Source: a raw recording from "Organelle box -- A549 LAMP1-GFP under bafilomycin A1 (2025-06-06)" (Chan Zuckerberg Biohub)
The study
Live A549 human lung adenocarcinoma cells, GFP-tagged at the endogenous LAMP1 gene, were given bafilomycin A1 (5 or 50 nM), which blocks lysosomal acidification, or the vehicle DMSO. Imaging began about 3 h or 20 h after treatment, with nine fields per condition; fields of one well may overlap and are not independent replicates.

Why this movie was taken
It is one field of the set comparing dose and time of treatment; it was not chosen for what it shows. Cells are uninfected and were given 5 nM bafilomycin A1 20 h before the first frame. Top left: LAMP1-GFP (lysosome marker). Top right: brightfield, one plane. Bottom left: nuclear stain. Bottom right: merge, GFP green and nuclei magenta. Spinning-disk confocal, 0.349 µm per pixel. Only four frames, at 20, 21.65, 22.65 and 23.65 h after treatment, so cells can move, divide or detach unseen between them. GFP is a maximum projection that may not span the full cell depth. Fluorescence is reduced in size and shown at fixed contrast with gamma 0.7; the brightest parts can saturate. Bleaching, drift and focus are uncorrected. There is no pre-treatment frame, and the vehicle controls are in other movies.

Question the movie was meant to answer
What are the distribution, size and brightness of the LAMP1-GFP signal and the state of the cells from 20 h after 5 nM bafilomycin A1, and do they change over the four frames?

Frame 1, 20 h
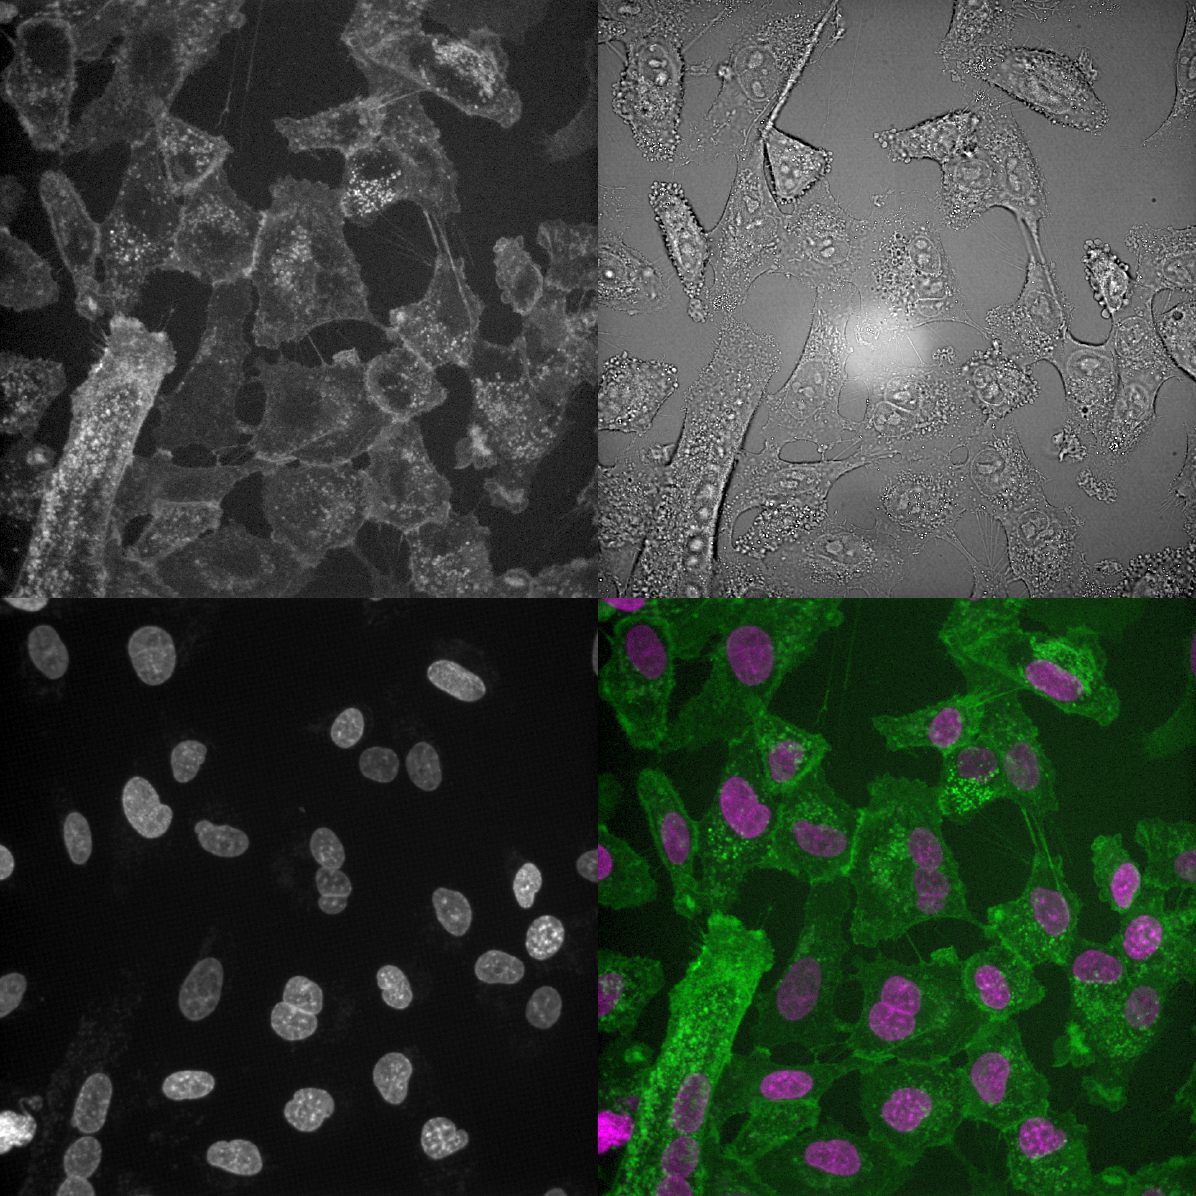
These A549 lung carcinoma cells carry GFP on endogenous LAMP1, a heavily glycosylated protein of the late endosome and lysosome membrane. Normally the V-ATPase pumps protons into these organelles, activating the hydrolases that digest endocytic and autophagic cargo. Bafilomycin A1 binds the pump's membrane sector, so undigested material is expected to accumulate. In neuroblastoma cells 1 nM has little effect and 10 nM or more inhibits profoundly [PMC3973706], so at 5 nM the block may be partial. LAMP1-GFP reports where the membrane protein is and how much there is, not pH, so acidification itself is not measured here.

After 20 h at 5 nM, most cells remain spread and attached, with smooth-edged interphase nuclei and no obvious mitotic figures; several narrower cells have bleb-studded margins. LAMP1 lies in many small puncta, clustered beside the nucleus in some cells and scattered in others, and also along cell margins and thin processes, which suggests a surface pool. Puncta hold only about a quarter of the cell signal, against more than a third in one vehicle field of the same age, so LAMP1 may have shifted from lysosomes toward a diffuse or surface pool; one vehicle field cannot settle it. Brightfield shows distinct small vacuoles beside the nuclei of one central cell, in the same region as its LAMP1 cluster; these could be swollen endolysosomes, but their identity is unproven. A long cell with at least three nuclei in a row is much brighter, perhaps partly because it is thicker. Several others have paired or lobed nuclei, and one intensely stained, lobed nucleus with a small looped appendage lies at the edge; it could be polyploid or dying.

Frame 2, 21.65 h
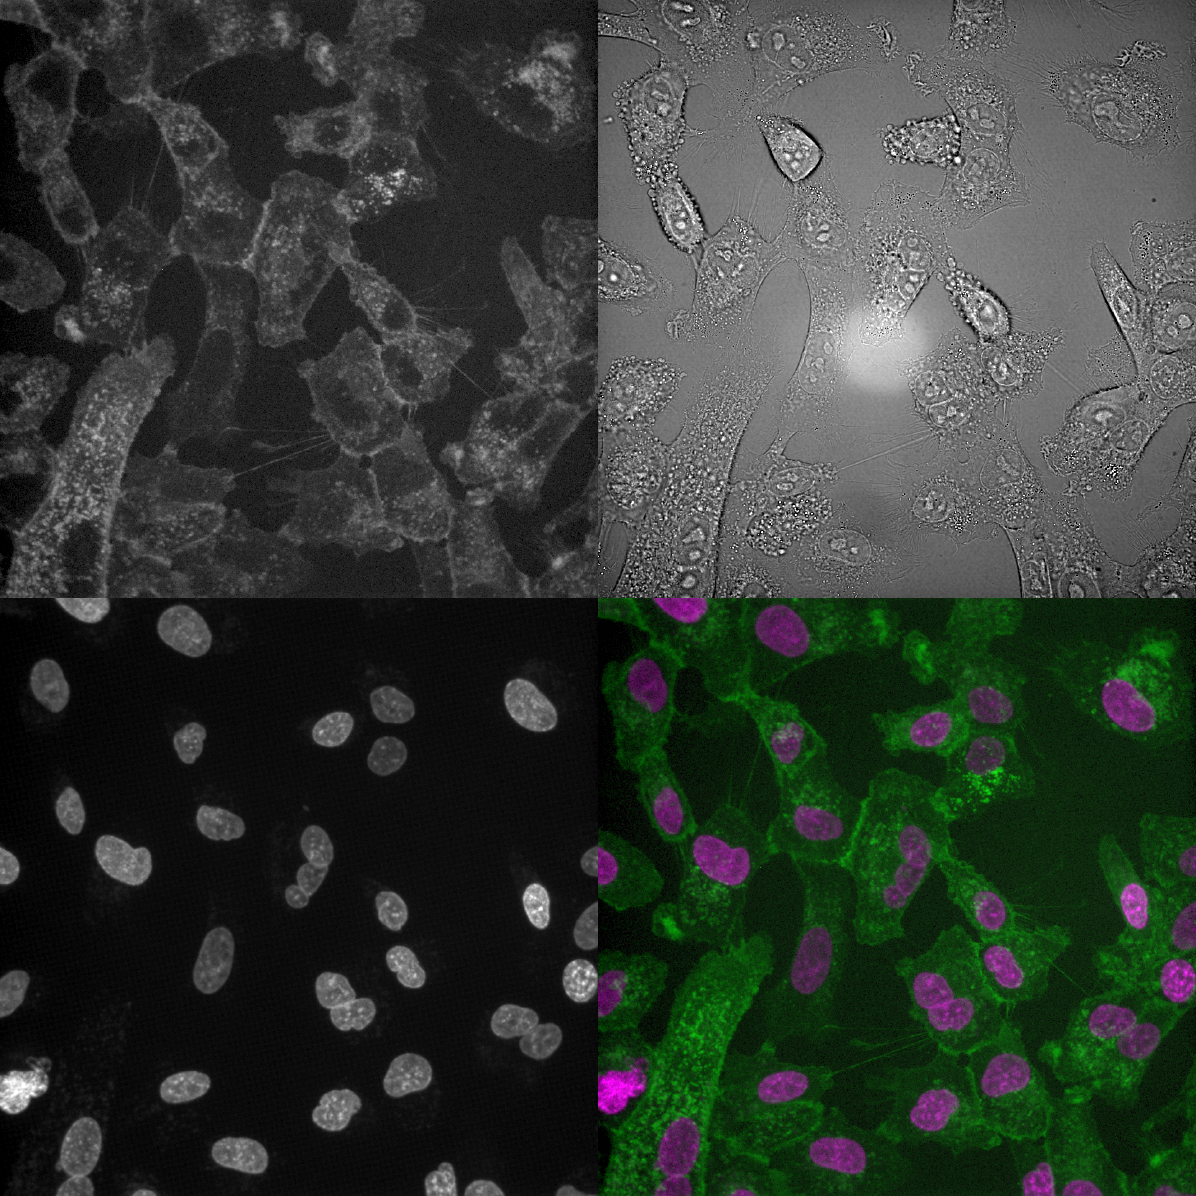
The cells remain motile nearly a day into treatment: they have exchanged neighbours, opened gaps and left thin strands across them, probably retraction fibres from retreating edges. Those strands carry LAMP1-GFP, which supports a surface pool. A flat cell that had been tethered to the upper trio by long processes has let go and contracted into a blebbing spindle, and LAMP1 outlines its blebs, again placing some at the surface. Its nucleus has lost nearly 30% of its projected area and become slightly brighter, as expected when a flattened nucleus is squeezed. The upper-right cell has done the opposite, going from a narrow, refractile shape to a broad, flat one, its nucleus broadening by about a fifth.

LAMP1 organisation has changed little. The upper-right cell keeps its juxtanuclear cluster, and the cell with the coarsest puncta keeps them beside its nucleus. LAMP1-GFP has fallen by about 22% across the field and by the same fraction in the long multinucleate cell, so that cell has not selectively thinned or lost LAMP1. A vehicle field dims at least as much over this interval, which points to bleaching rather than the drug.

The central cell retains its vacuoles, and its row of three touching nuclear lobes has bent, leaving a small round lobe at the end. The intensely stained edge nucleus has moved further into view with its looped appendage unchanged, so there is no sign that it is breaking up. No mitotic figures are visible.

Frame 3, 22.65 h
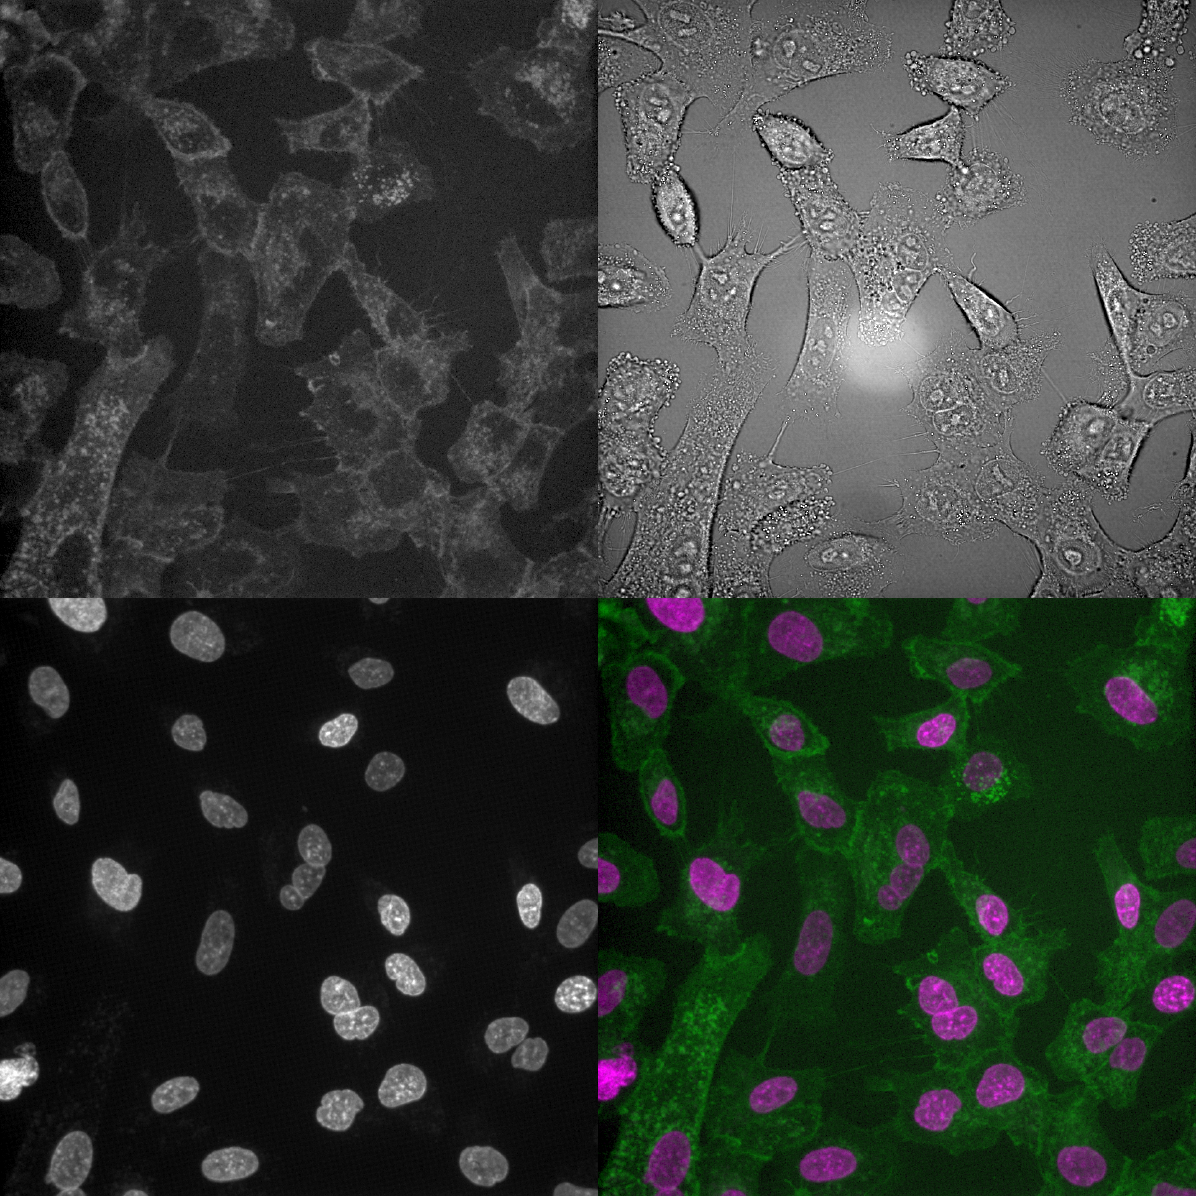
The cells keep pulling apart and reshaping, so adhesion turnover and contractility are probably still working. In the upper trio, one cell has moved away from the cell with coarse LAMP1 puncta and become spindle-shaped, while its neighbour has narrowed to a triangle. The triangular cell's nucleus stains about 1.7 times more brightly although its projected area is almost unchanged. Simple lateral squeezing does not explain that: more dye may have entered or stayed in, its chromatin may bind dye more readily, or the nucleus may have thickened or moved in focus. Stress is possible, but the nucleus has not fragmented. The left cell with the lobed nucleus has contracted into a spiky star tethered to its neighbours, and its nucleus is also brighter without being smaller. Most other nuclei have gained roughly a tenth, so the stain is rising generally.

LAMP1 distribution remains broadly stable through this movement: the coarse puncta stay beside their nucleus, and the long multinucleate cell stays densely punctate. LAMP1-GFP falls by about another fifth, as it does in a vehicle field, and the faintest puncta sink toward the background, so a lower count would not show lysosome loss. A LAMP1-bright ring about 3.5 µm across near one cell's margin has no matching vacuole in brightfield and sits beside a similar hook, so a membrane fold or ruffle is likelier than a swollen endosome.

The central cell keeps its vacuoles and its three-lobed nuclear chain, so that arrangement has persisted for an hour. No mitotic figures are visible.

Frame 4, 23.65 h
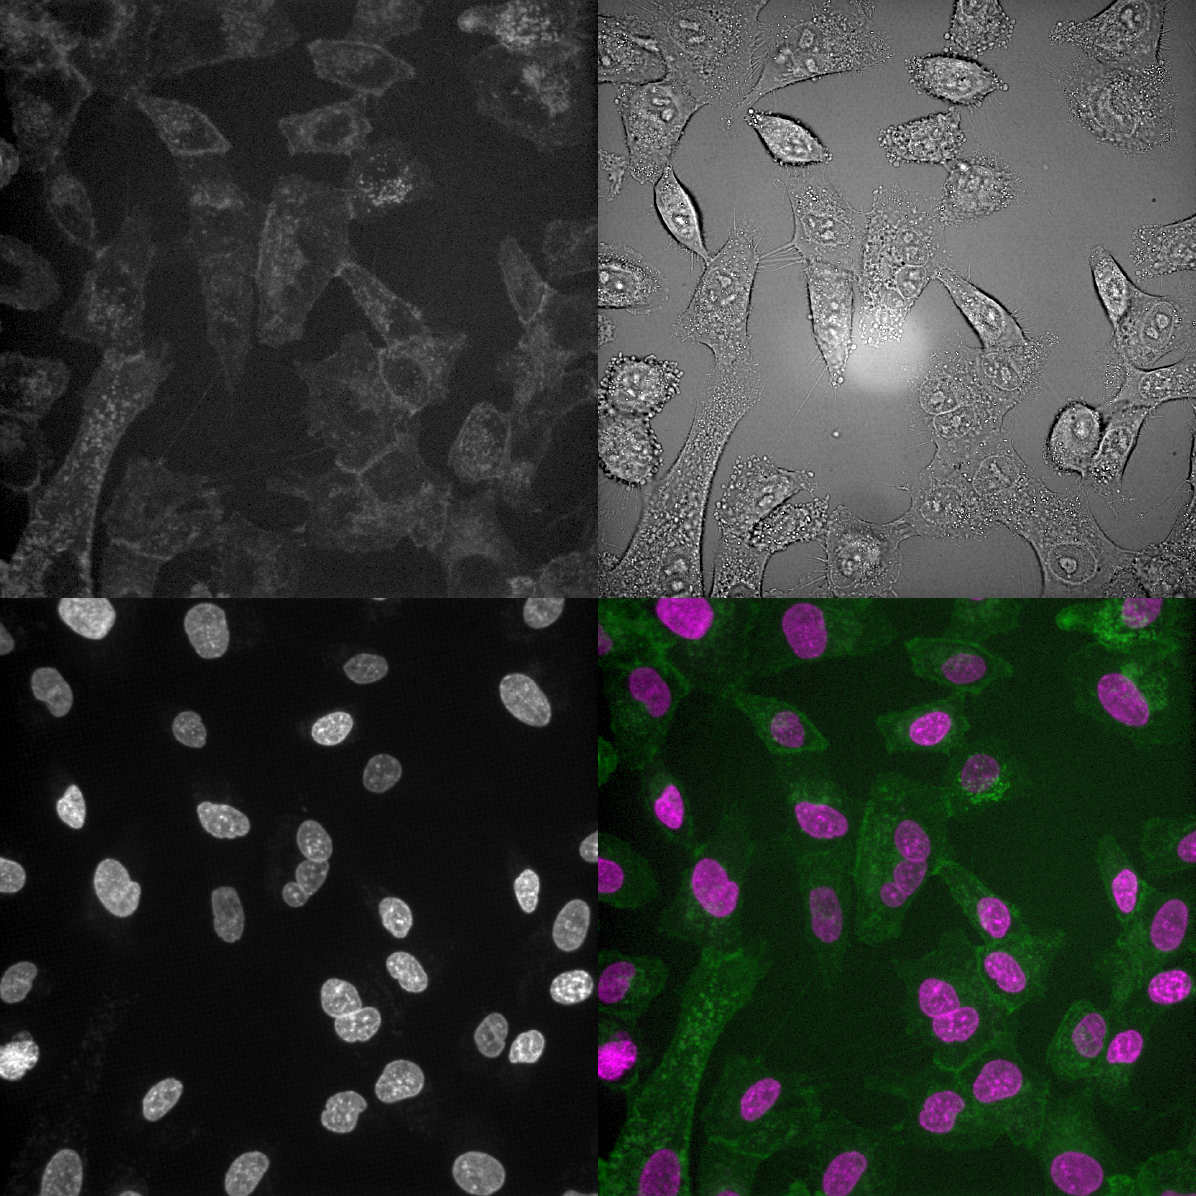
The cells are still switching between contracted and spread shapes, so cell contraction here is at least partly reversible. The triangular cell of the upper trio has broadened again and its margin is studded with blebs; its nucleus is about 10% wider in area but stays just as bright, so the earlier brightening was not undone by re-spreading. The spiky star cell has also broadened. The cell beside the vacuolated one has contracted into a spindle, and its nucleus has lost nearly a fifth of its area and brightened by about the same fraction while total stain barely changed, which fits mechanical compaction. Elsewhere, nuclei have brightened 1.7- to 2.3-fold in a single hour without shrinking, probably because dye uptake, retention or binding changed. At lower right, two close nuclei have separated with their own cell bodies, so that pair belonged to neighbouring cells, not one binucleate cell.

The intensely stained, lobed nucleus at the left edge is still in one piece, in a contracted, blebbing cell that keeps retraction fibres to the substrate; a large polyploid nucleus fits as well as a dying one.

LAMP1 keeps its punctate pattern, including the coarse juxtanuclear group; a brightly labelled cell has moved further into view at upper right. The small ring is no longer evident, and the vacuoles and three-lobed nuclear chain persist. LAMP1-GFP is now little more than half its 20 h level; vehicle fields lose about as much, so bleaching is the likeliest cause and the fall cannot be credited to the drug. Over 3.65 h there is no clear, shared LAMP1 redistribution or widespread cell loss, whereas in a vehicle field of the same age many cells round up and bleb.

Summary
LAMP1-GFP marks late endosome and lysosome membranes. The V-ATPase normally acidifies these organelles so that their hydrolases work; bafilomycin A1 blocks that pump, perhaps only partly at 5 nM, although neither pH nor degradation was measured here.

At 20 h, most cells were attached, with interphase nuclei. LAMP1 formed many small puncta, clustered beside nuclei or scattered, with a margin signal that suggests a surface pool. One central cell held vacuoles, and a long multinucleate cell was unusually bright.

By 21.65 h, cells had exchanged neighbours and left LAMP1-bearing strands across the gaps, and one had contracted into a blebbing spindle with LAMP1-lined blebs. At 22.65 h, more had contracted, including a star-shaped cell and a triangular cell. By 23.65 h, both had broadened again, while another had become a spindle, so the contractions were at least partly reversible and the cells kept remodelling their shape and contacts.

LAMP1 kept its punctate pattern throughout while its signal fell across the field. The nuclear stain rose instead, abruptly in some cells. One intensely stained, lobed nucleus at the edge stayed in one piece and may be polyploid or dying.

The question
The movie answers this partly. All four frames show small LAMP1 puncta, typically near 1 µm, juxtanuclear or scattered, a margin signal and strong differences between cells; the coarsest group stays beside its nucleus and does not enlarge. I saw no shared redistribution, but the faintest puncta fade into the background and small changes could be missed. GFP falls by about 46% from 20 to 23.65 h. Vehicle fields lose 43–55% over their own four frames, so the fall is not specific to the drug and is probably mostly bleaching. Most cells stay attached and motile, without visible mitosis or widespread death. One vehicle field at 20 h loses many cells to rounding and blebbing, so such changes in treated cells cannot be blamed on bafilomycin; imaging stress is a possible cause. At 20 h, puncta hold about 23–27% of the LAMP1 signal in two 5 nM fields, against 37% in that vehicle field and 36% in a vehicle field at 3 h. That suggests a weaker lysosomal and stronger diffuse or surface pool, but with so few fields, from one treated well at 20 h, it is only a lead.

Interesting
1. The central cell's vacuoles persist in all frames and lie within its LAMP1 cluster, but without resolved LAMP1 rims. They could be swollen endolysosomes, macropinosomes or lipid droplets. Persistence is fairly certain, identity is not. Test with z-stacks, fluid-phase dextran, a lipid dye and EEA1 or RAB7 staining.

2. Nuclear stain changes in two ways. In two contracting cells the nucleus shrinks while total stain stays nearly constant or falls slightly, which fits mechanical compaction. In several others, including the triangular cell, stain rises 1.7- to 2.3-fold within an hour without shrinkage and, in that cell, does not reverse on re-spreading. Vehicle nuclei brighten too, so this is probably changing dye uptake, efflux or binding, perhaps with stress; confidence is moderate. Test with 3D imaging of total stain, a fused histone marker, an efflux-pump inhibitor and reduced light.

3. The long multinucleate cell is LAMP1-rich, and a vacuolated cell has a three-lobed nuclear chain. Failed cytokinesis or fusion could raise organelle content, but thickness could explain the brightness and these cells may predate the drug; cells with multilobed nuclei also appear in a 3 h vehicle field. The link is weak. Test by tracking divisions from before treatment and comparing volume-corrected LAMP1 with ploidy in drug and vehicle wells.

